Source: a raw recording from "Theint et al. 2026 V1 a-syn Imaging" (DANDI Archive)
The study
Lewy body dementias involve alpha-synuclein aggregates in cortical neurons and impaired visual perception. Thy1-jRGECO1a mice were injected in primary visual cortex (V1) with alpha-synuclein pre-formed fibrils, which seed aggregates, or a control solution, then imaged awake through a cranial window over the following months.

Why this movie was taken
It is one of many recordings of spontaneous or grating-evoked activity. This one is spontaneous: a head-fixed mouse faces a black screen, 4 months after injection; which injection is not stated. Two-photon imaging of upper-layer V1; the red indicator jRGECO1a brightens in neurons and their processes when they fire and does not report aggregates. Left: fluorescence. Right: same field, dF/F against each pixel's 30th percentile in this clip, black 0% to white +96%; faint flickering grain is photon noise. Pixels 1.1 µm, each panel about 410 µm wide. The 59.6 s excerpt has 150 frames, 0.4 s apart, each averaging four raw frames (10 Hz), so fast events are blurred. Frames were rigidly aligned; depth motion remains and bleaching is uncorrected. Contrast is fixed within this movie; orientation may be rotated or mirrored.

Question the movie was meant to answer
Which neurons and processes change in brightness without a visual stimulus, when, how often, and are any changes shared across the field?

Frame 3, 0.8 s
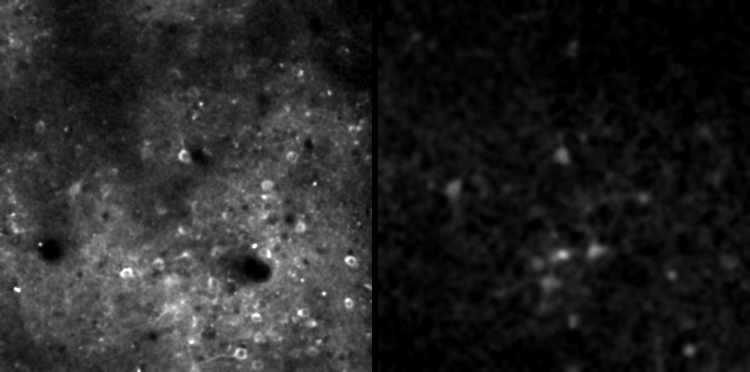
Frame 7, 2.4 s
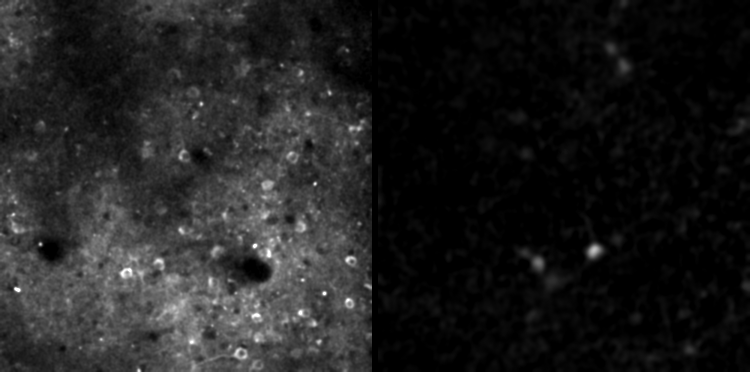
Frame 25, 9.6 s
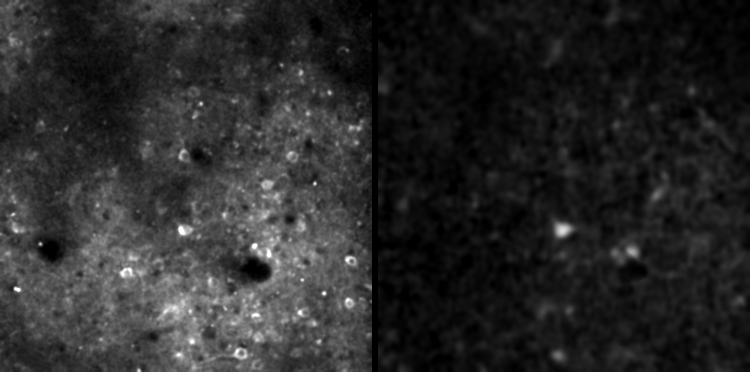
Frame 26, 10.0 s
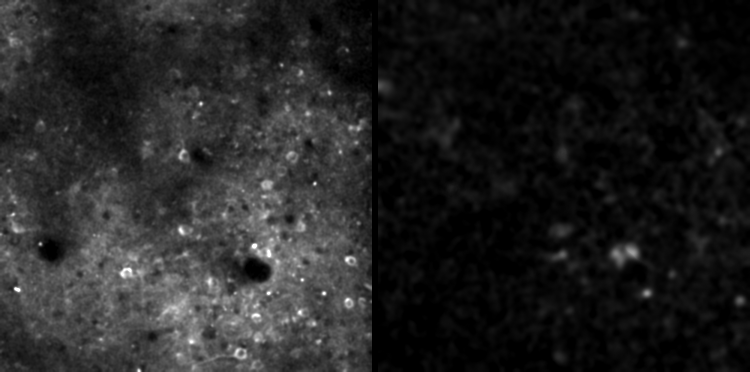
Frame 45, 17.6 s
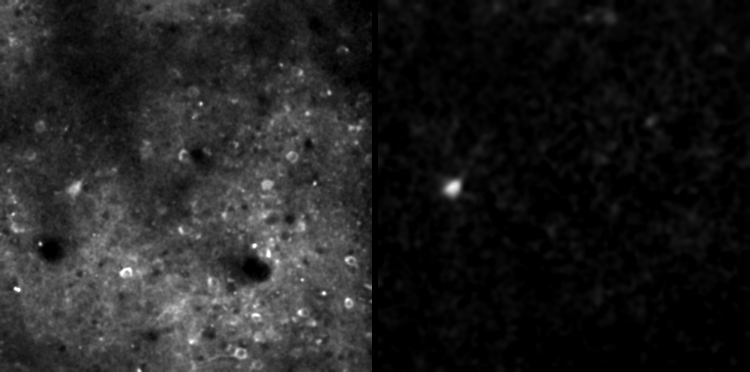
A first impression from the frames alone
A small elongated source recurs near the starts of the distant-cell/ring-soma bouts, like a third ensemble member. Seen: a spot with the same slanted shape and position brightens at 0.8, 10.0, 28.8, 50.8, 56.8 and 59.2-59.6 s, and faintly at 8.4, 9.6, 22.0 and 57.6 s. Most of these moments fall at a start or strengthening of the pair's firing. At 10.0 s it precedes the pair's 10.8 s peak. It is not clearly raised at 11.6 or 13.6 s, when the pair stays bright, nor in the 41.2 s event, which the pair sits out. The notes mention it only as one of several late sources. Inference: it could be a dendrite, bouton cluster or grazed soma sharing the onset drive, perhaps part of a neuron that adapts quickly. At 0.8 and 50.8 s it appeared without reported jitter, so sideways motion is a weak explanation.

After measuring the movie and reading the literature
A small process often fires as neighbours start
In one minute of spontaneous activity in mouse visual cortex, a small bright streak about 110 µm from a busy neuron started to flash within 0.4 s of that neuron's own starts in 9 of 13 cases, but in a second recording of the same field this happened in only 1 of 5, so the link is loose and may not last.

The main test outside this clip came out against the claim. In the grating movie of the same field the spot is present and active, yet only 1 of 5 of its onsets falls near a ring-soma onset (p=0.52), and the ring ranks 28th of 152 sources. Outside one shared bout the correlation is not above chance (0.19, p=0.07). Few onsets and a visual stimulus limit that test. The whole-session and z-stack tests could not be run.

The spot itself is real. A slanted streak 11-13 µm long, 111 µm from the ring-shaped soma, brightens with the same shape in raw difference images. Its transients reach 0.2-0.7 dF/F against noise of 0.064. The reader's moments and absences hold, with 57.6 s weak, but they cover only 8 of 15 transients.

Within the spontaneous minute, 9 of 13 spot onsets fall within a frame of a ring onset against 3.9 expected, and 9 of 15 ring onsets have a spot onset. The count depends on threshold: 10 of 18 gives p=0.052. Rises correlate at 0.51, above all 134 shifts, the ring is the best partner of 137 sources, and 109 clean frames still give 0.42. The spot averages 0.27 at ring onsets and 0.11 during sustained firing, although it is bright late in the last bout, at 59.2-59.6 s. The distant cell also shares 8 of 13 onsets in the same frame, but its rise correlation disappears when the ring is accounted for.

In 3 of 15 transients here and 2 of 7 in the grating clip the ring is quiet, so a branch of the ring cell is unlikely, though local dendritic events are not excluded. The likeliest reading, inferred, is a process of another neuron loosely sharing drive. Adaptation is untested: indicator half-decay is 110-180 ms, thin processes clear calcium faster, and the ring's own dendrite also sags.

Smoothing of 1-3 pixels cannot couple sources 111 µm apart. Averaging to 0.4 s can hide a lead or lag, display clipping flattens the ring's plateau and so may exaggerate the onset bias, and an excerpt of 600 from 3000 raw frames may not represent the session. Maximum projections were used only to find sources.

Coactive groups in awake V1 are known and tested the same way (PMC8376248). The source preprint was unreadable, and injection type is unknown. What remains new is one process in one minute: real, ordinary and not reproduced.

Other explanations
(1) Chance, or coupling that exists only in this minute, about 12%. For: only 9 matched onsets, autocorrelated traces, a spot picked by eye because it looked aligned, threshold dependence, failure in the grating clip (1 of 5). Against: circular-shift and family-wise tests, rank 1 of 137, both halves positive (0.62, 0.37).
(2) Distal dendrite or axon branch of the ring soma, about 10%. For: rank 1 partner; seed map links the spot to the ring's trunk; the ring's own proximal dendrite also peaks at onset and sags (0.41 to 0.17). Against: spot alone at 7.6-8.8 and 21.6-22.0 s, and at 20.0 and 30.8 s in the grating clip (0.52 vs ring 0.11); no continuous process seen. Local dendritic events could excuse some.
(3) Motion, focus or field-wide brightening, about 4%. For: correlation 0.41 with mean field; poor focus at 10.8 and 58.8-59.6 s. Against: survives removing those frames.
(4) Branch of the distant cell, about 4%. For: 8 of 13 onsets in the same frame as distant onsets; the 21.6 s event goes with the distant cell, not the ring. Against: distant bouts at 16.8 and 26.8 s lack the spot; the rise correlation vanishes when the ring is accounted for.
Fast adaptation cannot be decided: ring plateaus are clipped by the display, the ring dendrite sags too, and deconvolving the ring only raises r from 0.41 to 0.49.

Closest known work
Nearest opened: PMC8376248 (passages read): spontaneous ensembles of layer 2/3 cells in awake mouse V1, defined by pairwise coactivity against circular-shift surrogates. Same: distant spontaneous coactivity in V1, same kind of test. Differs: somata, GCaMP6, many cells and days. Left as new: only that one small process in this clip is biased to a neighbour's onsets; that did not hold in the grating clip.
PMC6664352 (passages read): review; calcium decays faster in thin processes than in somata, which can shorten a process's signal.
PMC6181368 (passages read): Thy1-jRGECO1a half-decay about 110-180 ms, so brief transients need no special mechanism beyond brief firing.
PMC6974354 (search abstract only): soma-dendrite coupling in V1 layer 5; bears on the same-cell rival.
PMC6458908 (search abstract only): slow coupling of neurons to population rate and arousal, prefrontal cortex.
PMC8643497 (search abstract only): cortical circuit dysfunction in an alpha-synuclein model; nothing matching in the opening shown.

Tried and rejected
Onset test in the grating clip: not significant at any of 4 thresholds and 2 windows. Motion, focus and field brightening: rejected by frame exclusion. ROI size and neuropil factor: no material effect. My earlier statement that nothing ties the spot to the distant cell was too strong: the event test does (8 of 13 same-frame); only the regression does not. Connecting streak at (208,197)-(210,213): r 0.30 and 0.18 with the spot, no clear transients, the upper part at chance in the grating clip; not accepted. Ring dendrites B and C: too noisy. Lead of spot over ring: none. Count of generic onset-type distant pairs: main 11 (shift max 9), grating 29 (max 11), mouse 698 7 (max 2), mouse 627 0 (only 3 strong cells); this says such pairs are not peculiar to this spot. Whole-session 10 Hz data and a z-stack were not available.

